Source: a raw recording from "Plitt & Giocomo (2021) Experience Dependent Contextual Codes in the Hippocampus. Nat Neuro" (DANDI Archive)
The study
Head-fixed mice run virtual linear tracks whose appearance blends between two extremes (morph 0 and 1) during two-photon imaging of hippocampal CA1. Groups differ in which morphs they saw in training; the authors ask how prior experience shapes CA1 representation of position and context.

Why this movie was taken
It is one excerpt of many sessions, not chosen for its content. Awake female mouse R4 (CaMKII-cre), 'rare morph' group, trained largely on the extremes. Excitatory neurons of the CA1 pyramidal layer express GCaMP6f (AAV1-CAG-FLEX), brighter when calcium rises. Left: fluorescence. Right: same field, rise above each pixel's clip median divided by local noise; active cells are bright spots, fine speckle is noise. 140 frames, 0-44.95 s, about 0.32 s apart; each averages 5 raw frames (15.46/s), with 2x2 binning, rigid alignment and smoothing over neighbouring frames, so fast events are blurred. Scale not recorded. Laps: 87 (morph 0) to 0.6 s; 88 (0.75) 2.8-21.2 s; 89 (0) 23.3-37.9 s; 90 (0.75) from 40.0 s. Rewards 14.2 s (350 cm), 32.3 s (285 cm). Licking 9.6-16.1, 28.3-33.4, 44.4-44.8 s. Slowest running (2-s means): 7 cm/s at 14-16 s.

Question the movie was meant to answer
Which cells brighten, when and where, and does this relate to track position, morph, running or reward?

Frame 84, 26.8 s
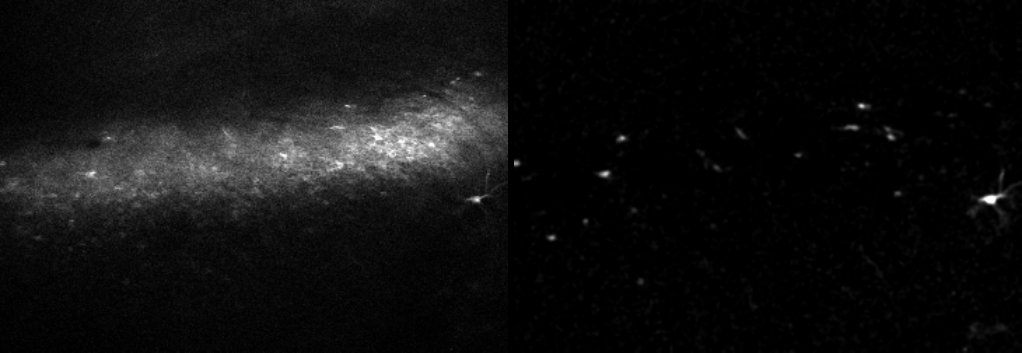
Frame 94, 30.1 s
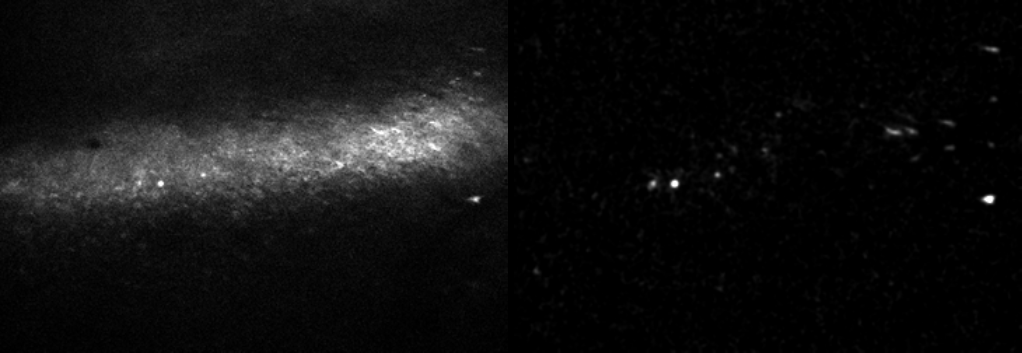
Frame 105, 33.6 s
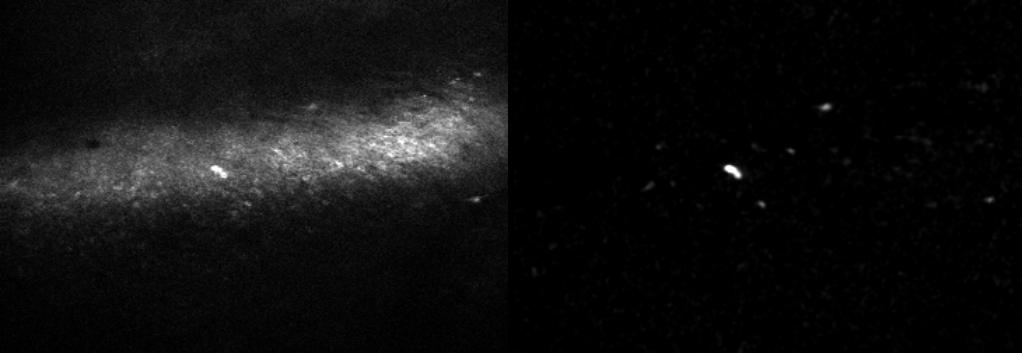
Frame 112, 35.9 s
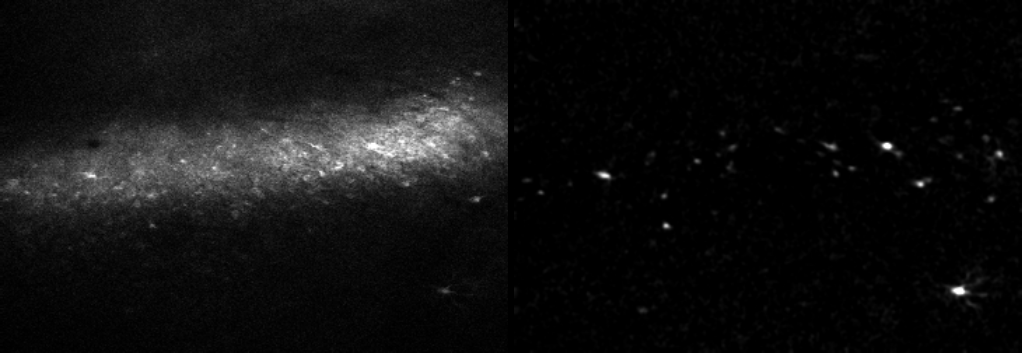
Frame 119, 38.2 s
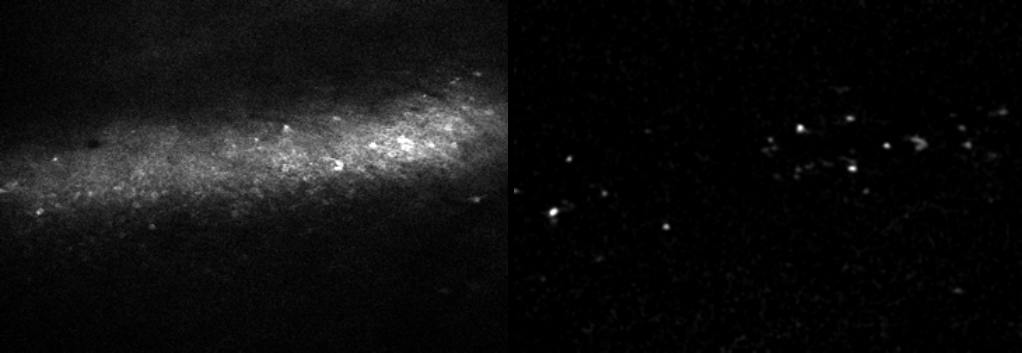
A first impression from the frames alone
Many cells fall silent together at reward while running is slow, and one cell intensifies. Seen: at 32.0 s active cells span the layer. By 33.3-33.6 s almost all are dark except a very strong mid-layer source (then its adjoining neighbour) and a fading upper-edge tailed source. Activity is broad again by about 34.6-34.9 s. Inference: recorded speed was low (about 15 cm/s near the start of the recovery), so cells driven only by place should linger. A shared drop in about one second suggests a common cause, such as a surge of inhibition or a state change at consumption, with a few cells escaping it. Lap 88's reward had fewer recruits, but several cells (below the layer, mid-layer, dim end) stayed bright through it, so the shut-off is not obligatory. A gap between successive fields remains possible.

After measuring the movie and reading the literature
Hippocampal cells pause briefly after a reward
In short clips from five mice, the number of lit hippocampal cells was below its clip average about one second after all 11 rewards, clearly so after 5 of them, apparently because few new cells switched on while the lit ones faded; why this happens was not tested.

The comparison that would decide the cause could not be run: rewarded and unrewarded stops at the same place, morph and fine-grained speed. Nor are interneurons or field potentials available. What follows is therefore a description with an inferred cause.

The dip is real. In the main clip active CA1 cells fall from 22 at 32.0 s to 8 at 33.6 s, the clip's minimum, and return to 19 by 35.6 s. The image neither shifted nor defocused, and the dark frames are plain to the eye. Yet independently timed cells would reach a trough this deep by chance about half the time, so this one reward proves little.

The shut-off account fits less well. Offsets were no more clustered than elsewhere, and the 19 cells that peaked around 32 s faded with the same half-decay as 400 other events. Recruitment came just before reward, then thinned for two seconds, and the calcium drained away unreplaced. The strong mid-layer cell was already rising before reward, so it is better seen as a late member of the sequence.

Across movies the pattern is firmer. At 0.8-1.8 s after reward activity was below the clip average in 11 of 11 cases from five mice, but by more than 1 SD in only 5 of 11, from three mice. Dropping any one mouse leaves the average dip. In the four held-out mice it passes a test allowing every lag (p=0.012), also with focus regressed out (0.03), but not with coarse speed regressed out (0.098). The image does change slightly at reward, notably in other3, so part of that mouse's dip may be motion.

Slowing alone is a poor explanation: of 11 unrewarded slow moments only one lies below -1 SD. That one is a full stop in the rewardless clip of the same mouse, where the field reaches zero active cells, so reward is not necessary either. Lap 88's reward barely dents activity.

My reading, at about 60%, is that stopping, licking and consuming interrupt running-driven recruitment while ripple-related firing is also low. The ripple part is borrowed from head-fixed rodents: PMC12303588, the nearest paper opened, and PMC8545395. The first also reports most units rising after reward, which goes against a general silencing. Active inhibition stays possible and untested. Frame averaging and smoothing blur timing but would not create the dip; the short excerpts limit the count to 11 rewards. The source paper could not be opened, so it may already show this.

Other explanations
(a) Reward-specific active inhibition with a few cells escaping (first reader's idea), about 15%. For: deep dips after 5 of 11 rewards against 1 of 11 unrewarded slow moments; speed-regressed dip p=0.017 over all 11. Against: normal decay, no excess of simultaneous offsets, silence in other5's unrewarded stop, weak dip at lap 88; held-out speed-regressed p=0.098. Mechanism untestable: only excitatory cells are labelled.
(b) Ordinary gap between successive place fields in the main clip, about 15%. For: depth and onset gap both within the shuffle range; 0 of the 19 burst cells were active in 9.5-12 s of lap 88 (morph 0.75), so their fields cannot be checked. Against: similar lows at reward sites from 260 to 317 cm in other mice. An unrewarded slow pass of roughly 271-310 cm on lap 88 keeps 20-34 cells active, but the morph differs.
(c) Brain motion or focus change at reward, about 10%. For: structural match falls at +0.5 s (-1.44 SD, p=0.009; held-out -1.66 SD, p=0.014), strongly in other3 (-2.5, -1.5 SD), and both focus- or speed-regressed dips in other3 are smaller (-0.99 and -1.44; -0.65 and -0.58 SD). Against: match normal in the main dip (+0.4 SD) and other2 (+0.2, +0.1 SD). Caution: in the main movie the match falls when cells are active (r=-0.66), so it is not a pure focus measure.

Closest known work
Nearest opened: PMC12303588 (passages read): head-fixed rats given random water; ripples are suppressed after reward and by small movements. Same: head fixation, CA1, reward-locked quieting. Differs: rats, no running track, field potentials, and most units increased firing shortly after reward with only a subset unchanged or decreasing.
PMC8545395 (Klee et al. 2021; passages read): head-fixed mice, sound conditioning; CA1 suppressed in the trace before reward, and the most ripple-reactivated CA1 assemblies suppressed in trace and reward periods. PMC12303588 cites Klee et al. 2021 for fewer ripples during water intake. Differs: no navigation, electrodes, suppression begins before reward.
PMC12229891 (passages read): treadmill mice; goal-referenced cells cluster near run onset after reward; the ~6 s stationary period after reward is excluded from its place-cell analysis. Differs: the pause is not analysed.
PMC12229899 (passages read): same laboratory, CA1 sequences relative to reward; no pause in passages read. PMC12712063 (passages read): CA1 cells ramping from run onset; not this.
Left as possibly new: only the imaging description of a roughly one-second gap in CA1 recruitment after reward during virtual navigation, with quick recovery. No exhaustive literature search was possible.

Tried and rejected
Synchronous shut-off: offsets not exceptional, decay ordinary. Exceptional burst before reward: 14 onsets in two frames against a shuffle 95% of 17 and a clip maximum of 19. Focus loss in the main clip: match normal. 'Slowing alone' as a sufficient cause: not supported by 11 unrewarded slow moments. Right-panel spot counts for other6: dominated by speckle, replaced by ROI traces. Threshold choice: dip holds at 3, 5 and 8 noise units (-1.07, -1.08, -1.11 SD). Raw-data handling: averaging 5 frames plus 1-2-1 smoothing blurs times by a few tenths of a second and cannot by itself create a dip, but hides brief firing and makes the order of burst and reward less certain; fixed display contrast hides weak signals in the right panel, which is why left-panel ROIs were used; the 45-s excerpt sets the baseline and gives few rewards; other3's second reward lies at the clip end, so its recovery is unseen. A check failed on a syntax error, rerun as a check.

